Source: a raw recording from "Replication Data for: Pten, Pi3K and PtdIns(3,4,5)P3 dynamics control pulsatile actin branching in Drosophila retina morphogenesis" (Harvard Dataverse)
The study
The authors film living Drosophila retinas by confocal microscopy, comparing wild-type eyes with eyes altered in Pten, Pi3K or Rac, using reporters of junctions, F-actin, myosin II, Abi, PIP3, Rac1, Pi3K and Pten. Pi3K makes the membrane lipid PIP3; Pten removes it.

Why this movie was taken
It is one of three wild-type recordings of the same reporter pair, collected to follow Pten alongside F-actin. Green is GMR-driven GFP::Pten2; magenta is GMR-driven Lifeact::Ruby (F-actin); overlap is white. The view is face-on. As general background, each ommatidium has four cone cells inside two primary pigment cells, surrounded by lattice cells and bristles. The eye is probably pupal; exact age is not recorded. There are 83 frames about 60 s apart, 0 to 82.0 min; stated scale 0.133 µm per pixel. No stimulus is recorded. Stacks were z-aligned, smoothed and projected; this file is the maximum of two projections, apparently from different depths, so depth is lost. Contrast is fixed per channel. The eye is curved and the slab thin, so dark areas, fading or jumps may reflect focus, bleaching or movement.

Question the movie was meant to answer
Where are tagged Pten and F-actin found in the retinal cells, and do their levels or positions change over time, together or separately?

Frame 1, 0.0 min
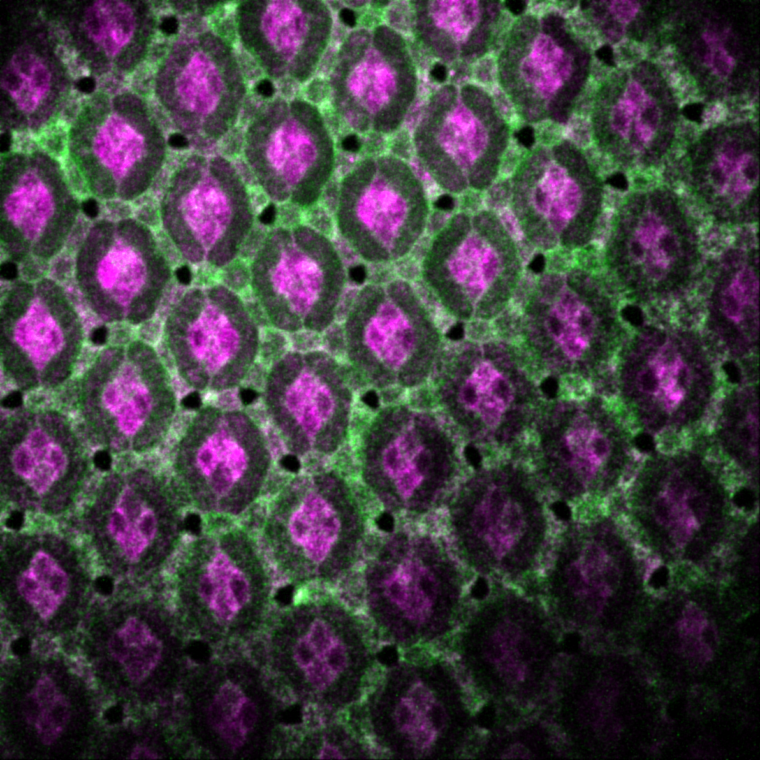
This is a fly retinal epithelium seen face-on, in which each ommatidium packs four cone cells inside two primary pigment cells. Secondary and tertiary lattice cells, with bristles, join these units into a honeycomb. In such epithelia, actomyosin shortens cell contacts while branched actin, promoted by Rac, can expand them. PIP3 made by Pi3K often favours Rac activity, so Pten, by removing PIP3, could restrain expansion. The movie asks whether tagged Pten and F-actin rise, fall or move together at these contacts.

Patterning is already advanced: primary cells fully enclose the cone cells and meet at short seams at both poles, and lattice cells mostly form a single row between ommatidia. One vertex, with two neighbouring bristle profiles, departs from the regular pattern. Lifeact is strongest over the cone cells, whereas GFP::Pten is more prominent in lattice cells and along the primary–lattice boundary, where the two partly overlap. Primary cell interiors are low in both. Their ratio differs between neighbouring lattice cells, perhaps from uneven transgene expression or different contractile states. Bristle profiles are dark, probably because GMR drives little expression there. Because Pten is driven transgenically, its abundance need not match the endogenous protein, and dimming toward the edges probably reflects curvature. One frame cannot reveal dynamics.

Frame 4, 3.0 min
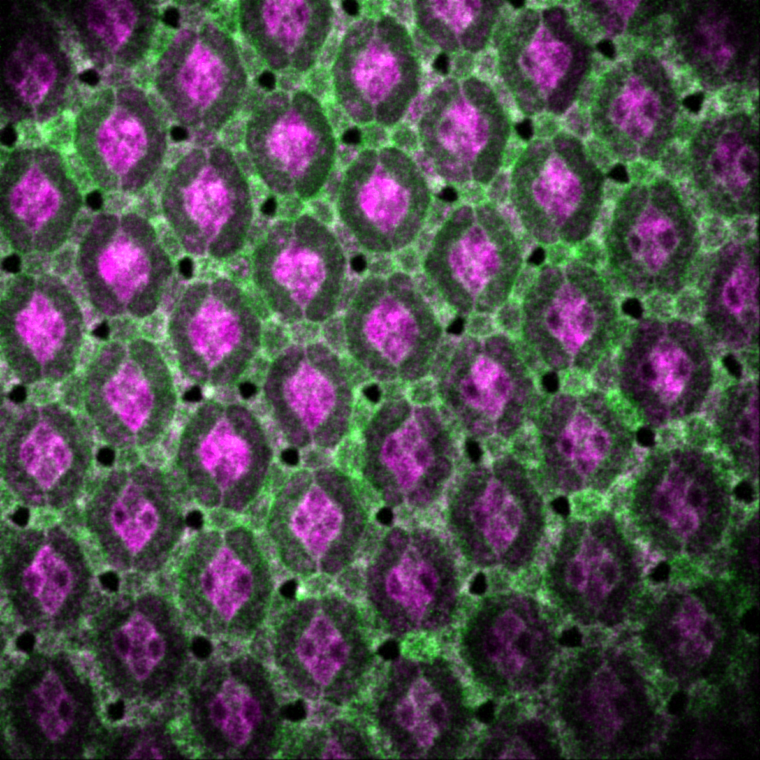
The epithelium keeps its cell arrangement over these three minutes: each pair of primary cells still encloses its cone cells, and no lattice cell visibly swaps neighbours, as expected if patterning is nearly complete. The actin within this stable lattice appears less fixed. Lifeact and GFP::Pten texture shifts from minute to minute in lattice cells, and small Lifeact spots come and go, probably through actin turnover or pulsing. No sustained rise or fall of either marker, or consistent lead of one over the other, can yet be separated from flicker.

Some differences between cells do persist. One lattice cell beside a bristle stays Lifeact-rich and Pten-poor throughout, and some paired primary cells keep unequal GFP::Pten. That favours uneven transgene expression over short-lived contractile states. The focus rich in both markers between the two neighbouring bristles also endures, perhaps a stable actin-rich contact. Recovery of signal toward the dim margin accompanies whole-tissue drift, so it probably reflects focus rather than Pten or actin accumulation.

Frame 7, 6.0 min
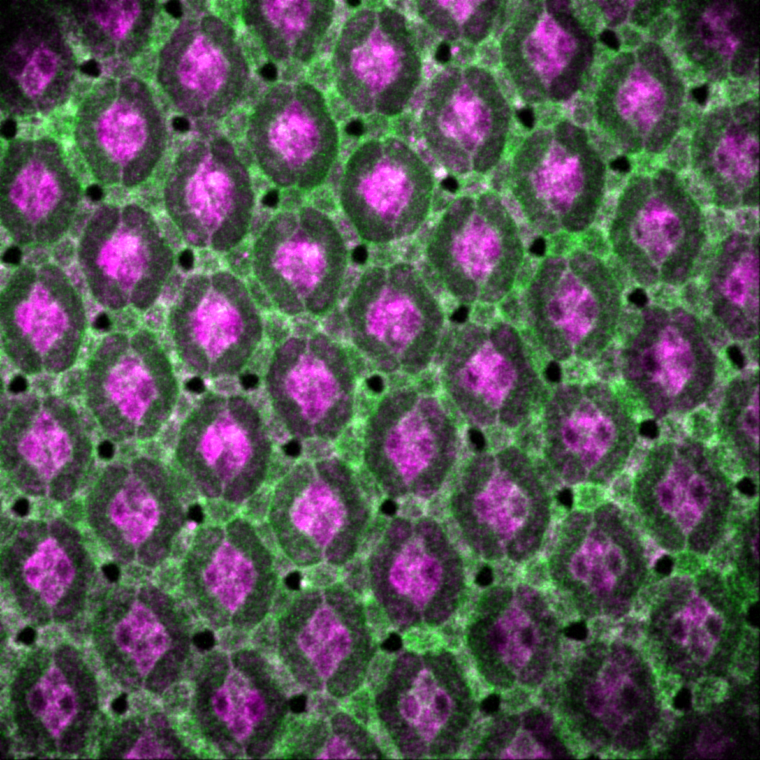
The lattice keeps its cell arrangement, but beside the bristles small actin-rich foci change within minutes. Next to one bristle, a broad patch already rich in both Lifeact and GFP::Pten tightens into a compact focus by 4 min and lasts to 6 min, when it looks slightly more Lifeact-weighted, while Lifeact puncta appear in the adjoining lattice cell. This probably reflects local actin rearrangement at a bristle–lattice contact. The overlap does not show Pten recruitment, because folded or stacked membrane would raise both signals, and a focus shift could also contribute.

The focus between the two neighbouring bristles shrinks after 4 min but is still bright in both markers at 6 min, so that contact outlasts the minute-scale flicker of the surrounding texture. Elsewhere, lattice cells stay Pten-rich and cone cells Lifeact-rich. Both markers are brightening together, mostly toward the dim margin, which again accompanies drift and is probably focus.

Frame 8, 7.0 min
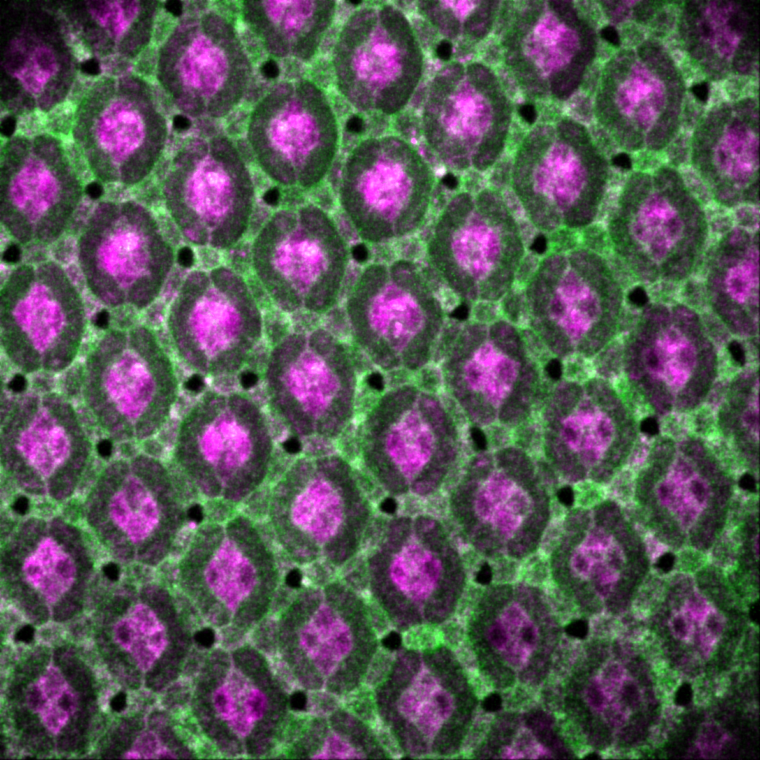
Little changes over this minute: the lattice keeps its neighbours, and the actin-rich focus beside the bristle outlasts the flicker around it. It stays compact and rich in both markers, so the Lifeact weighting I described at 6 min is not a sustained shift away from Pten. In the adjoining lattice cell, Lifeact puncta remain lined up along the cell's length and carry little matching GFP::Pten. This suggests that small actin assemblies can form or persist there without local Pten enrichment, although pulsed assembly and slight focus changes remain hard to separate.

Lattice cells remain Pten-rich and cone cells Lifeact-rich. The finer cone-cell texture shifts, probably through turnover of apical actin or small changes in the sampled depth, with no sustained trend in either marker.

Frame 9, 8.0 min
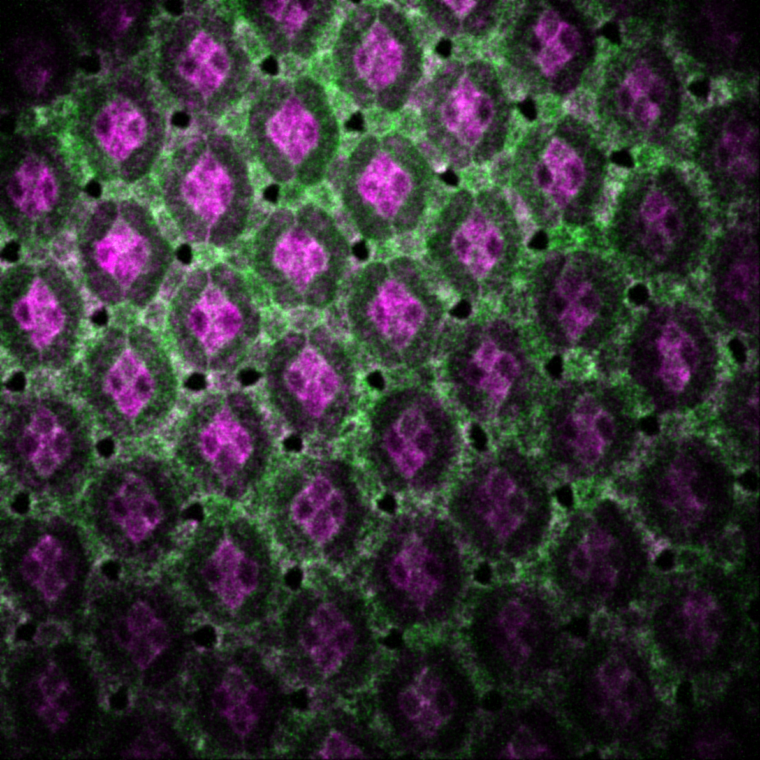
The retina most likely moved relative to the imaged slab here, rather than losing Pten or actin. GFP::Pten and Lifeact dim together across cell types within one minute, by more than half toward every margin and most steeply on the side that was already dim, while the crown of the eye keeps about 95% of its signal and the cell arrangement holds. A bright cap shrinking toward its crown is what a dome-shaped eye gives when the sampled depth shifts outward; bleaching, depolymerisation or a change in illumination would not readily produce it.

The new depth is informative. Many cone cells that showed a bright Lifeact meshwork now resolve as four-cell groups, with the flanking pair losing more signal than the contacts, a look that ommatidia toward the dimmer side already had at 7 min. The dense mesh therefore probably occupies a different, narrower level from the contacts, and if the shift was outward, a slightly deeper one; a projection cannot prove this. The crisp GFP::Pten rim between primary and lattice cells also softens, so this enrichment may be confined to a particular level of the contact.

The focus beside the bristle remains rich in both markers, whereas the Lifeact puncta lined up in the adjoining lattice cell are no longer distinct. Turnover and loss of focus cannot be separated for them.

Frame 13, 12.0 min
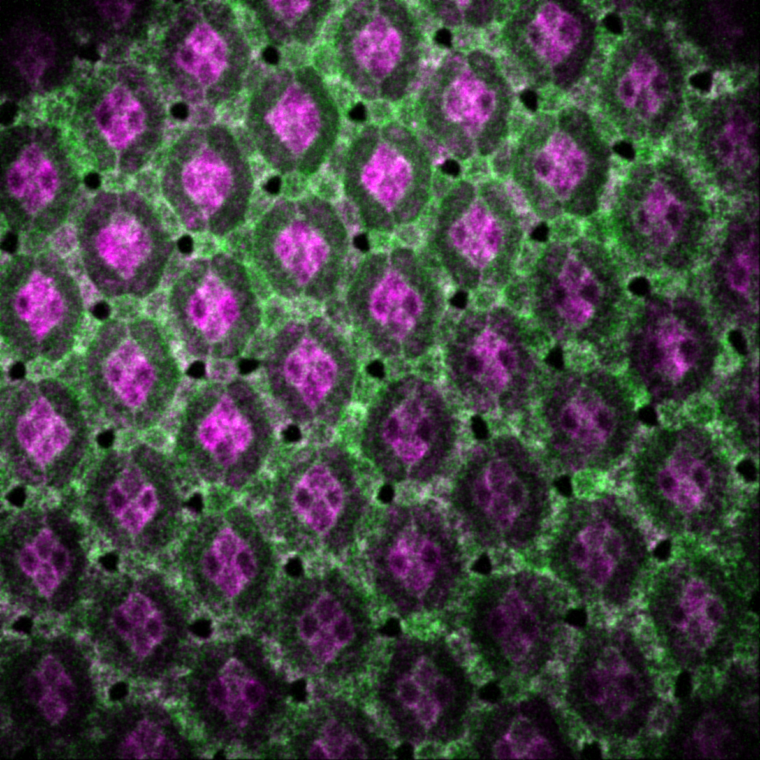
The cells hold their arrangement while Lifeact and GFP::Pten recover together across the dimmer side, slowly at first and more clearly from 10 min. This reversal supports tissue movement through the slab, rather than bleaching or protein loss, as the cause of the 8 min dimming. As lattice outlines and primary–lattice rims sharpen again, GFP::Pten regains its crisp boundary signal. Pten-rich lattice cells beside several bristles stay Pten-rich, as expected if expression differs between cells.

The Lifeact mesh also fills in over some cone-cell groups. In others, the two flanking cone cells, probably anterior and posterior, keep darker interiors than the pair toward the primary seams. Their actin-rich surfaces may sit at a different height or carry less actin.

Between the two neighbouring bristles, a small Lifeact-outlined profile is now clear, so the "focus" I described there was perhaps part of its cortex. The focus beside the other bristle shrinks but persists, so local actin turnover remains possible.

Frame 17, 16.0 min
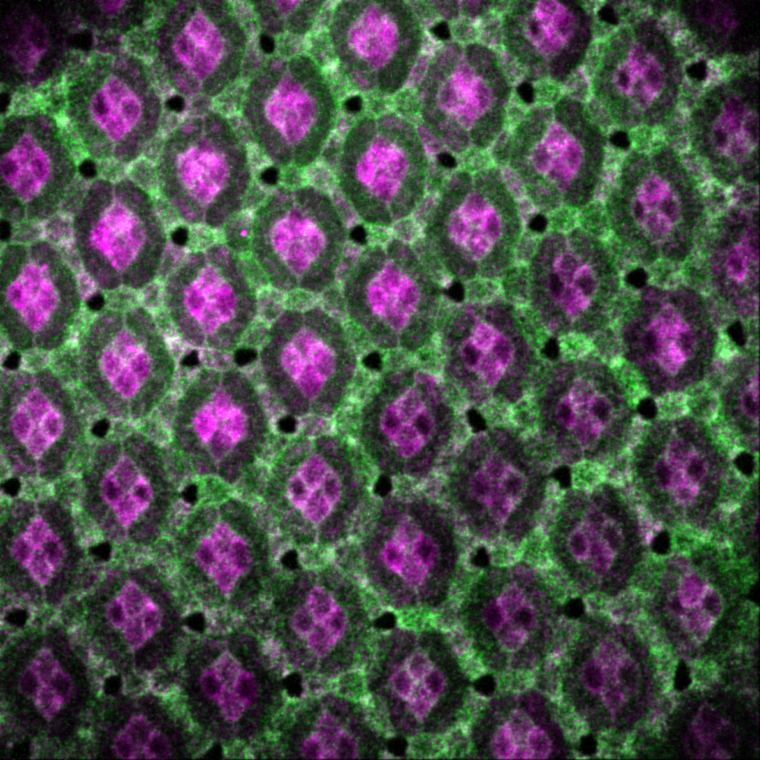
The lattice keeps its neighbours, but one lattice cell, probably a tertiary cell where three ommatidia meet, gains a compact Lifeact punctum. It is faint at 14 min, bright by 15 min and still present at 16 min. GFP::Pten shows no matching spot, although the cell's surroundings are Pten-rich. This could be a small actin assembly formed without local Pten enrichment. It could equally be an endocytic or lysosomal body, since red fluorescent proteins often survive acidic compartments that quench GFP (PMC4207750), or a structure carried into the slab.

The actin-rich focus beside the bristle, which had been shrinking, is lost as a compact spot by about 13 min and stays absent to 16 min, so it was long-lived but not permanent; disassembly and a depth change remain possible. On the dimmer side, cone-cell groups and lattice outlines continue to brighten in both markers, again probably from focus. Lattice cells stay Pten-rich and cone cells Lifeact-rich, with no sustained change specific to one marker.

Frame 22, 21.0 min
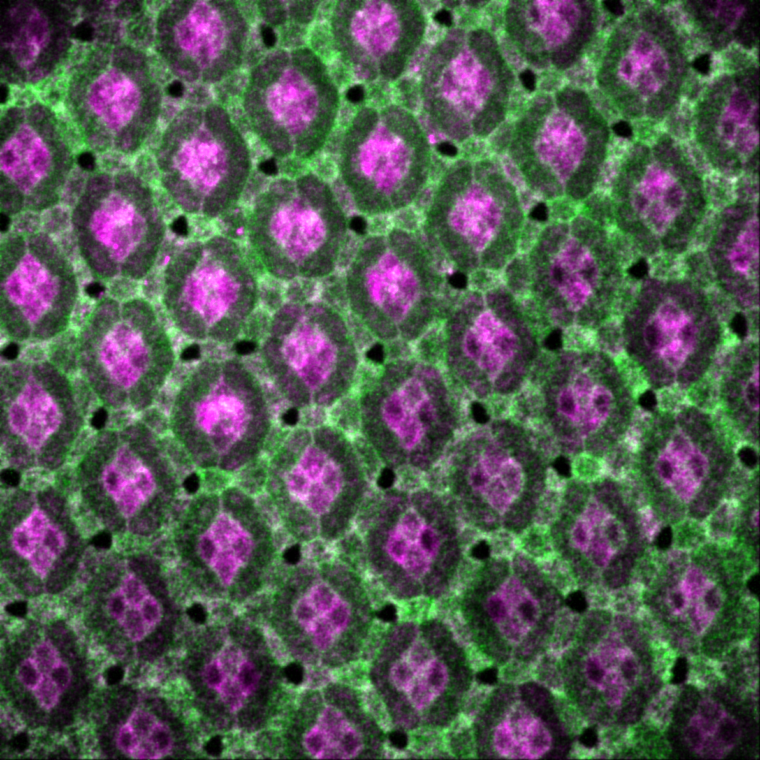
Several lattice cells now carry compact Lifeact puncta with no matching GFP::Pten, and at least one of these structures comes and goes. The punctum in the probable tertiary cell is gone at 17 and 18 min, then a similar one is bright at nearly the same place from 19 to 21 min. Either one long-lived body is moving through the imaged depth, or actin is reassembling at a preferred site. Surrounding outlines stay sharp while it is missing, which makes a whole-tissue focus shift less likely. By 21 min a short, elongated punctum lies in a nearby lattice cell, and another sits beside a different bristle. Motile endosomes or lysosomes with quenched GFP would explain the Pten-poor appearance as well as local actin assembly would.

The cells keep their neighbours, and the cone-cell actin mesh shifts in texture without a sustained trend. Lattice cells remain Pten-rich, so these puncta have no visible link to Pten levels or contact length.

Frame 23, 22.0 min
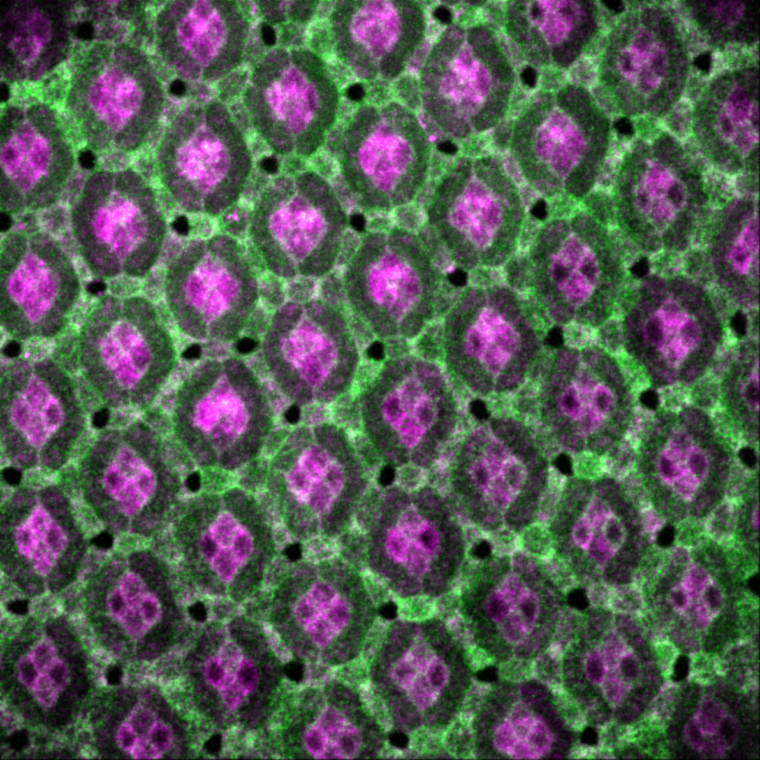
The Lifeact punctum in the probable tertiary cell changes shape and position within this minute, while the cell's neighbours and outlines hold. At 21 min it was compact, with a fainter spot nearby. By 22 min it is a dimmer, irregular cluster lying closer to that fainter spot, displaced by more than the slight tissue drift. A motile endosome or lysosome moving or splitting would fit this, but so would one actin patch disassembling as another assembles beside it. One-minute sampling cannot tell these apart.

The elongated punctum in the nearby lattice cell is no longer distinct, whereas puncta beside two bristles persist, one of them fainter. These structures therefore turn over independently, not as a tissue-wide pulse. None shows a matching GFP::Pten spot.

Lattice cells remain Pten-rich and cone cells Lifeact-rich. The cone-cell mesh rearranges only within its usual flicker, so there is still no coordinated trend.

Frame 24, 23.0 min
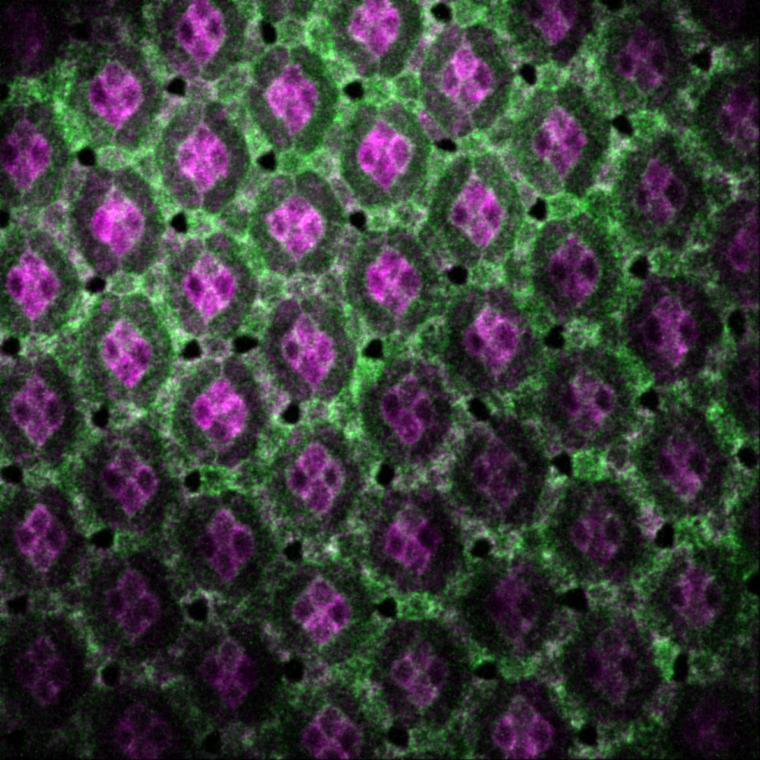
The retina has probably shifted relative to the imaged slab again, as at 8 min, rather than losing actin or Pten. Within one minute Lifeact and GFP::Pten dim together across much of the eye, most steeply toward the same dimmer side, while every cell keeps its neighbours.

Where lattice cells remain bright and fairly well outlined, the cone cells still change: their dense Lifeact mesh thins and reveals four-cell groups, with the flanking pair darker inside. Cone-cell cortical actin therefore probably occupies a narrower layer than the lattice-cell signal, although rapid actin loss in cone cells alone cannot be excluded.

The Lifeact cluster in the probable tertiary cell and the puncta beside the two bristles are no longer distinct, perhaps because they lay in the layer that was lost. Since lattice outlines can survive such a shift, my earlier use of sharp outlines to argue against focus for the 17–18 min disappearance was too strong. Lattice cells remain relatively Pten-rich.

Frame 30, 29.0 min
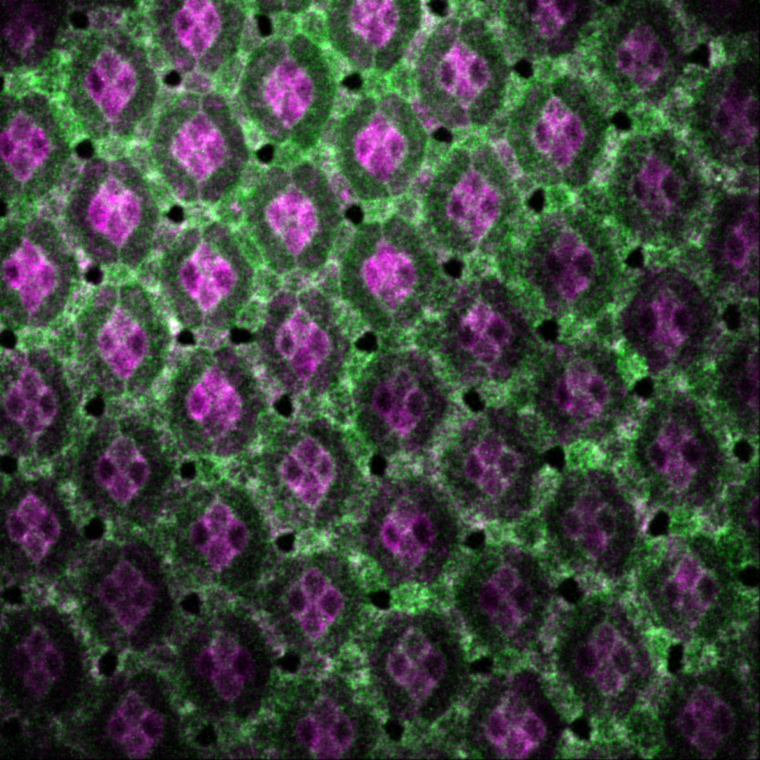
Individual ommatidia now brighten and dim out of step with their neighbours, so a shift of the whole retina through the slab cannot be the only cause of the fluctuations. One dim ommatidium gains clear cone-cell outlines by 26–28 min, then weakens at 29 min. A neighbour peaks near 25 min and fades, and another dims around 26–28 min before partly recovering. At the peaks, cone-cell contacts gain Lifeact and some GFP::Pten. Small independent height changes of each ommatidium could carry these contacts in and out of the slab, perhaps driven by contractility. Local actin pulses are also possible, but the shared rise does not show Pten recruitment.

Cells keep their neighbours, and a Pten-rich lattice cell beside one bristle stays Pten-rich while its surroundings fluctuate, supporting uneven expression. Beside the paired bristles, a compact focus rich in both markers is visible from about 26 min and persists to 29 min, probably cortical actin with membrane at a bristle–lattice contact. Beneath these fluctuations, GFP::Pten gains slightly on Lifeact, by about 5% over the field from 23 to 29 min, perhaps from faster bleaching of the red tag or continued Pten expression.

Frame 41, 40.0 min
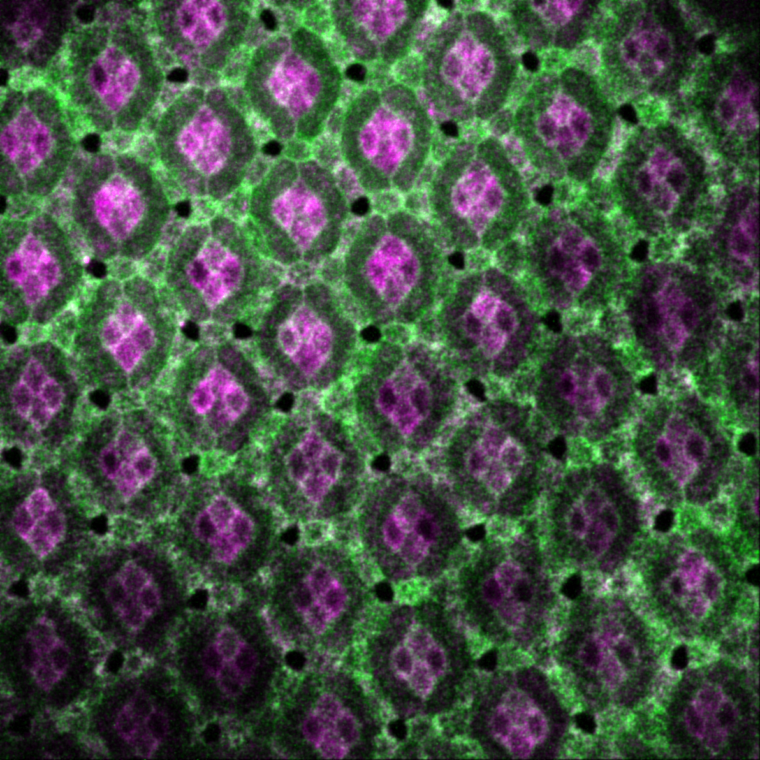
Ommatidia keep rising and dimming out of step, and the pattern now favours small height changes over actin pulses confined to cone cells. One dim ommatidium loses cone-cell Lifeact until about 34 min, then brightens by 36 min and stays brighter to 40 min. As its cone cells return, the surrounding primary–lattice rim sharpens in GFP::Pten and its primary cells lighten. A neighbour recovers later, its four-cell outlines clearest at 40 min, while another peaks around 33–34 min and then fades. Several cell types changing together suggests that each unit moves through the slab, perhaps pushed by neighbours or contractility, though a shared local actin change remains possible.

Pten-rich lattice cells beside two bristles stay Pten-rich while adjacent ommatidia fluctuate, again pointing to uneven expression. By the paired bristles, the focus shrinks to a smaller, more Lifeact-weighted spot; a compact focus also marks another bristle, rich in both markers from about 32 min. No cells exchange neighbours. On the brighter side GFP::Pten creeps up by roughly 10% in lattice and primary cells while Lifeact there stays nearly level, so the two markers are slowly separating; continued transgene expression is the simplest guess, and unequal bleaching could contribute.

